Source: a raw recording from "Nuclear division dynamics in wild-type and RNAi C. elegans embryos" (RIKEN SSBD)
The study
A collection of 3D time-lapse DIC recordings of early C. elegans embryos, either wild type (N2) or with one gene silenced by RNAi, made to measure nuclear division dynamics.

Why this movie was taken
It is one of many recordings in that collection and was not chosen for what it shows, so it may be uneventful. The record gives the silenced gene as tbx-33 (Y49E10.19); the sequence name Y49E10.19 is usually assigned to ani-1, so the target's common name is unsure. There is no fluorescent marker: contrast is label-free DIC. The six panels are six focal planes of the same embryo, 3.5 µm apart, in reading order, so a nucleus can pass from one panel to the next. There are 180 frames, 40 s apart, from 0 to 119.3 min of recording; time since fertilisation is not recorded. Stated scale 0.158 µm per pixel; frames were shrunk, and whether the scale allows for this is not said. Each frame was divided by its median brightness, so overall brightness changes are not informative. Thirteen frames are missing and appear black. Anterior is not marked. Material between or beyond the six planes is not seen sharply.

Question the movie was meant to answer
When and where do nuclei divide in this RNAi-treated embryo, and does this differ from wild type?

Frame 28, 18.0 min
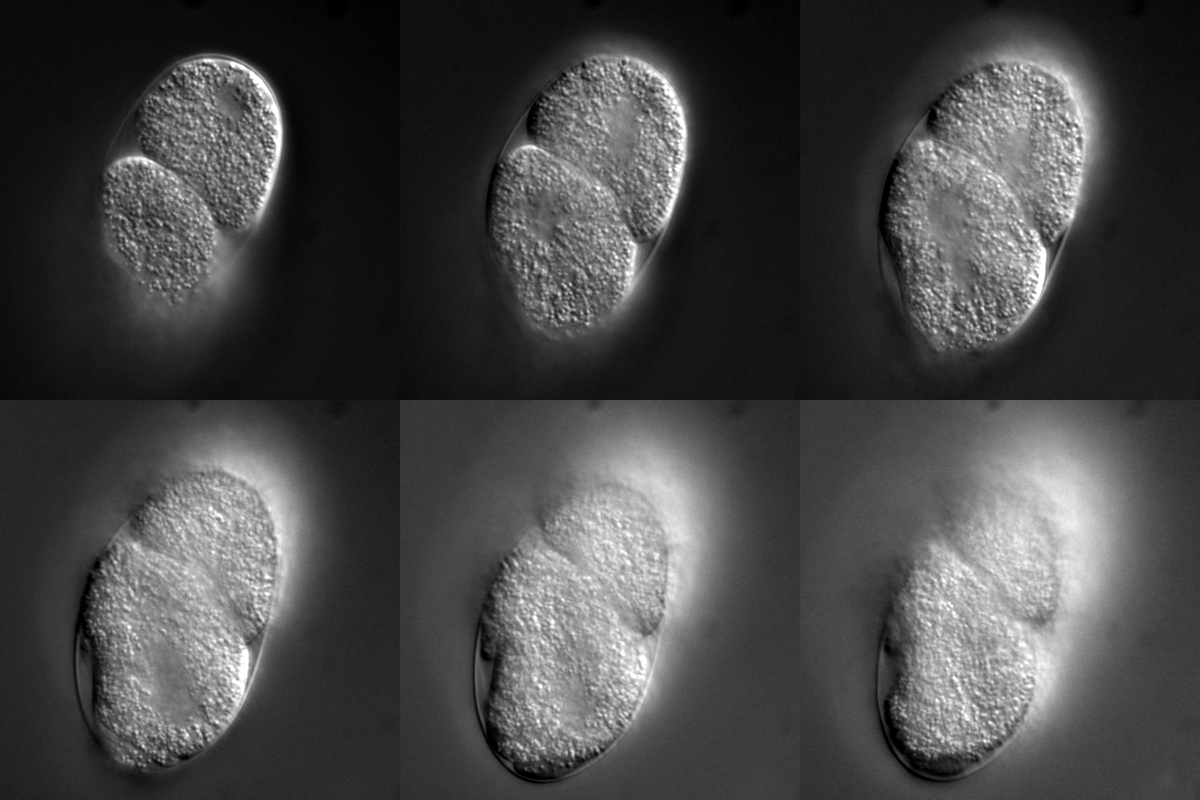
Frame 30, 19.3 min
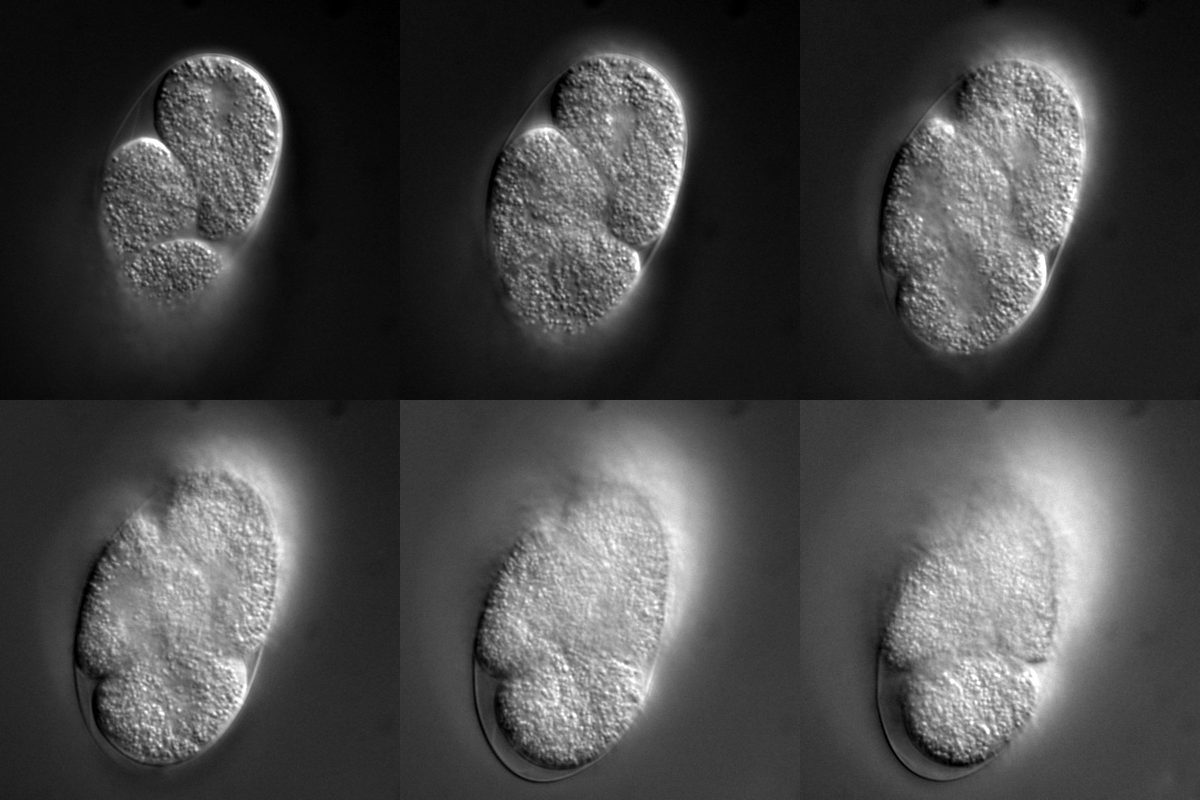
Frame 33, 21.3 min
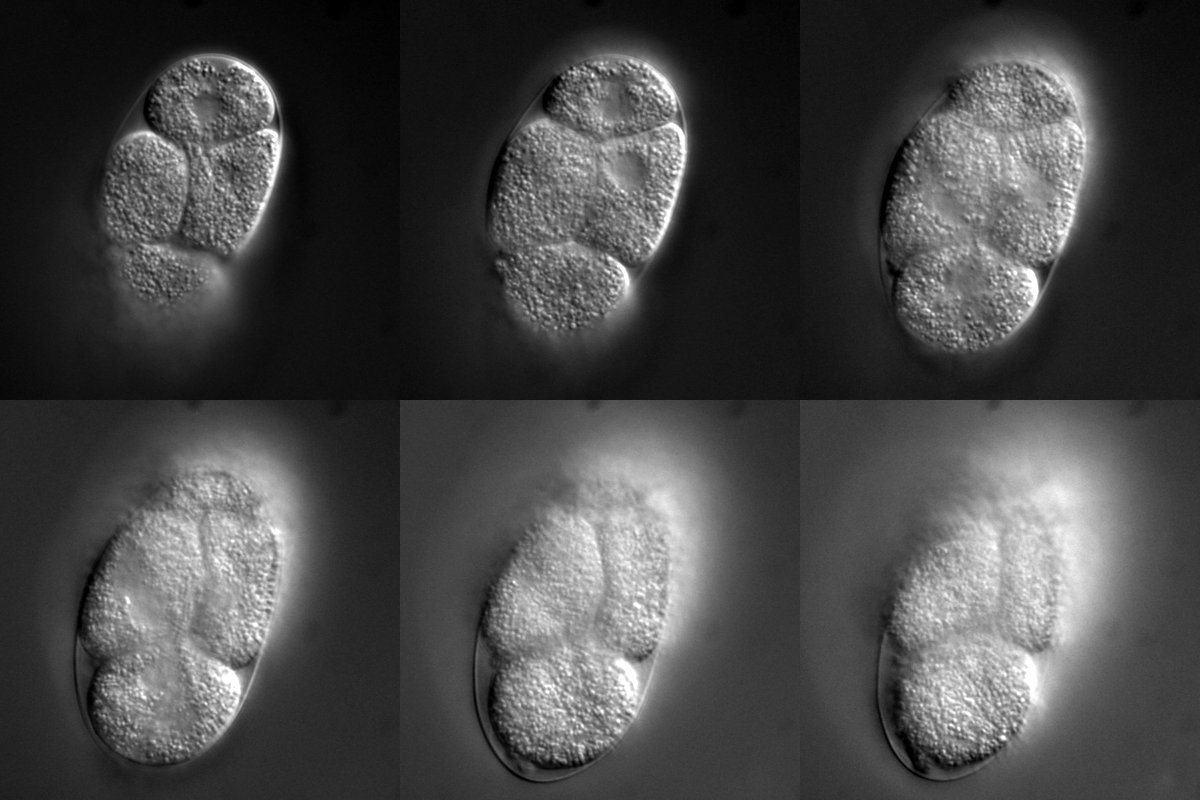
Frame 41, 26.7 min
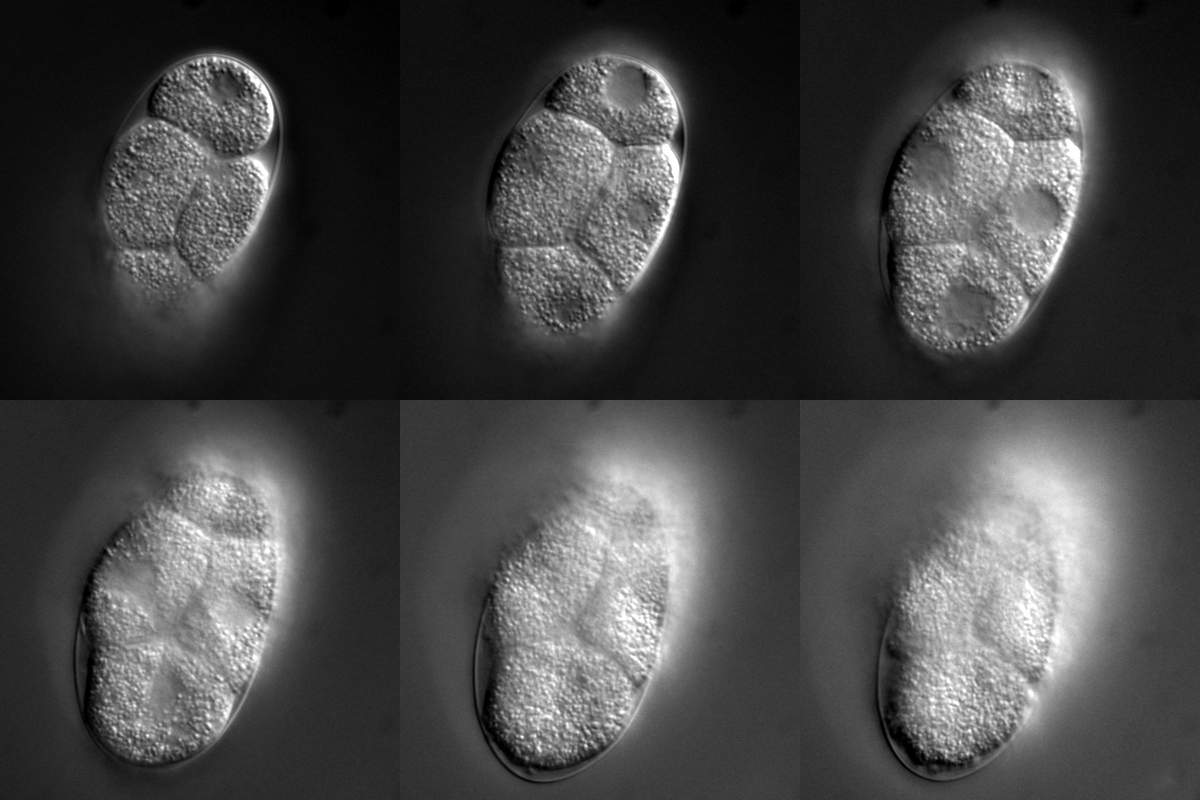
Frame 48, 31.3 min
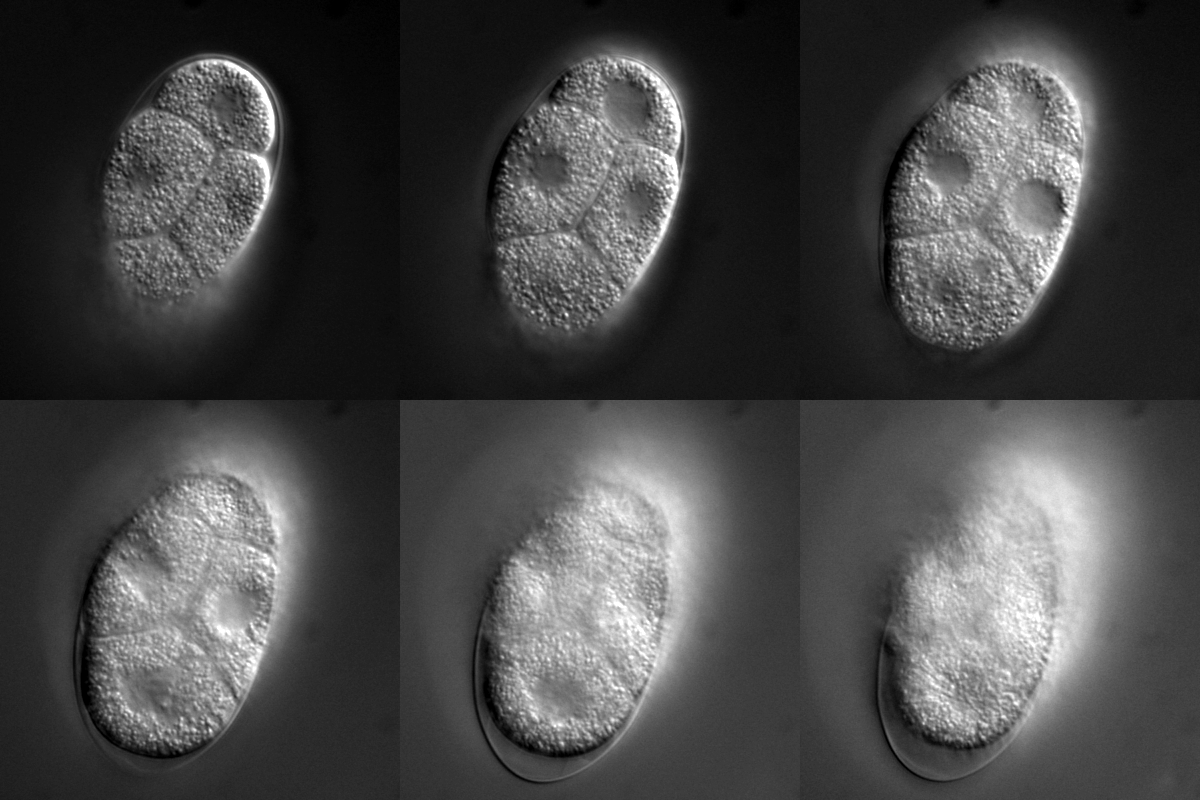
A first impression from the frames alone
AB daughters alone are slow, so EMS divides before them. Seen: AB furrows at about 18 min. The ABa and ABp nuclei are still bounded at 31.3 min, EMS loses its nucleus by 32.7-33.3 min and furrows at 35-36 min, and ABa and ABp divide at about 37-38 min. Known: wild-type AB daughters divide before EMS. In two wild-type embryos of this collection they cleaved 13-15 min after AB's furrow, against about 20 min here. EMS (about 15-16 min) and P2 (about 20 min) keep roughly wild-type intervals in the same frames, so a timing error or general cooling cannot explain a delay limited to one lineage. Inference: the AB pair lost the usual advantage of the anterior lineage in entering mitosis. A CDC-25/PLK-1 imbalance, a checkpoint delay or local damage could do this. A second embryo with the same RNAi kept the normal order, so the gene is not shown to be the cause.

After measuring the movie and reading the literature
Front cell pair of one embryo divides late
In one of six worm embryos examined, the two front cells of the four-cell stage took about 19-20 minutes to divide instead of 13-16, so a neighbour that normally divides after them pinched in two first; the cause is unknown, and a second embryo with the same gene silenced did not do this.

What could not be tested comes first. There is no chromatin, spindle or checkpoint marker, so neither the exact start of mitosis nor a cause can be shown, and one normal replicate speaks against a consistent gene effect.

In a normal four-cell worm embryo ABa and ABp divide together, a few minutes before EMS. In 1 of 6 embryos examined, this one, EMS pinched first; in 5 of 5 others (4 wild type, 1 same RNAi) EMS still had its nucleus when the AB daughters cleaved. The larger cell of the two-cell embryo divided first, at 18.0-18.7 min, so identities are sound. EMS lost its nucleus at 33.3-34.0 min and furrowed at 36.0-36.7; ABa and ABp cleaved at 37.3-38.0. At 40.0 min E already had a large nucleus, the AB granddaughters small ones.

The lead of EMS is only 1-3 frames, but the AB interval is clearly long: about 19-20 min against 12.7-16 in wild type and 14 in the replicate. The preceding cycle and EMS were near normal. Comparison furrows were timed from sparse thumbnails and movement peaks, to about 1-2 frames.

The first reader placed the delay before mitosis, saying both nuclei were bounded at 31.3 min. For ABa this is doubtful: its crisp outline was lost at about 29-30 min and a smooth column through several planes followed, which I read as a spindle seen end-on. That would put 6-8 min between envelope loss and cleavage, against about 2-4 min elsewhere. For ABp the time is open between 30.7 and 33.3 min. Two measurements went against a firm statement: ABa's smooth patch at 33.3 min was as large as a nucleus, and shape did not separate ABp's nucleus from its spindle. I therefore give slow mitosis about 50%.

Could the recording produce this? Frames f41-f58 are complete and this is raw DIC without projection. Planes 3.5 um apart and spindles along z blur envelope loss and may hide early furrows by a frame or two, which could affect the order but not a 3-7 min longer interval.

Later AB waves were also late, although the slowest wild type comes close. The closest paper opened, PMC7972452, reports faster P1 descendants after size equalisation and laser delay of one cell; here it is the AB daughters that are slow. What remains new is a single unexplained case. The dataset paper was not found.

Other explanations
(1) Late entry into mitosis alone (first reader's reading), about 25%: for, ABp is ambiguous to 33 min; against, ABa blurs at about 29-30 min, before EMS.
(2) Both late entry and slow mitosis from generally slow AB-lineage cytoplasm, about 15%: for, later AB waves are also late; against, AB itself divided on time, and the later waves overlap the slowest wild type.
(3) Late visibility of furrows that lie parallel to the focal plane, about 5% as the whole explanation, but it could shift the 1-1.5 min order: against, the AB-daughter furrows in the other movies have the same orientation and were scored alike, and nuclear re-formation gives the same order.
(4) Swapped lineage, missing frames, clock or temperature, under 2%: f41-f58 are all present, EMS and the previous cycle are normal.
(5) Reduced AB/P1 size difference: not tested by volume; AB still looks larger and the 2 min asynchrony remains.

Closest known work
PMC7972452 (opened; passages read): making AB and P1 equal in size reduces AB-P1 asynchrony and speeds P1 descendants; 405 nm light on the P1 nucleus delays P1 by 132 +/- 94 s. Same: relative timing of the two lineages is changed, and local nuclear light can delay one cell. Differs: here the AB daughters are slow, AB-P1 asynchrony of about 2 min is kept and EMS is near normal. Left as new: one embryo with EMS cleaving before both AB daughters, without a cause.
Abstracts only, not opened: PMC5058509 (cell-type-specific replication-stress delays); PMC11022077 (spindle-checkpoint delay in pam-1 zygotes); PMC10488725 (late anaphase in spd-3 mutants with high PLK-1); PMC13104992 (checkpoint delay stronger in germline than in somatic cells).
No paper was found that reports this order after Y49E10.19/ani-1 RNAi.

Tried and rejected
Suspected that AB daughters had divided unseen along z before EMS: rejected by f55-f61. Texture-area and shape scores as a breakdown clock: worked for EMS in main (f51-52) but failed elsewhere, including wild-type EMS (patch stays large at f54 in 030221_02, where the images show breakdown at about f53-54) and ABa in main (plane 1 background). Close views of AB/P1 furrows in the comparison movies could not be shown (picture limit), so those times rest on thumbnails every three frames and movement-energy peaks, good to about 1-2 frames. Not measured: AB/P1 volume, ploidy, polar bodies, lineage-resolved later cycles. One unblinded scorer.

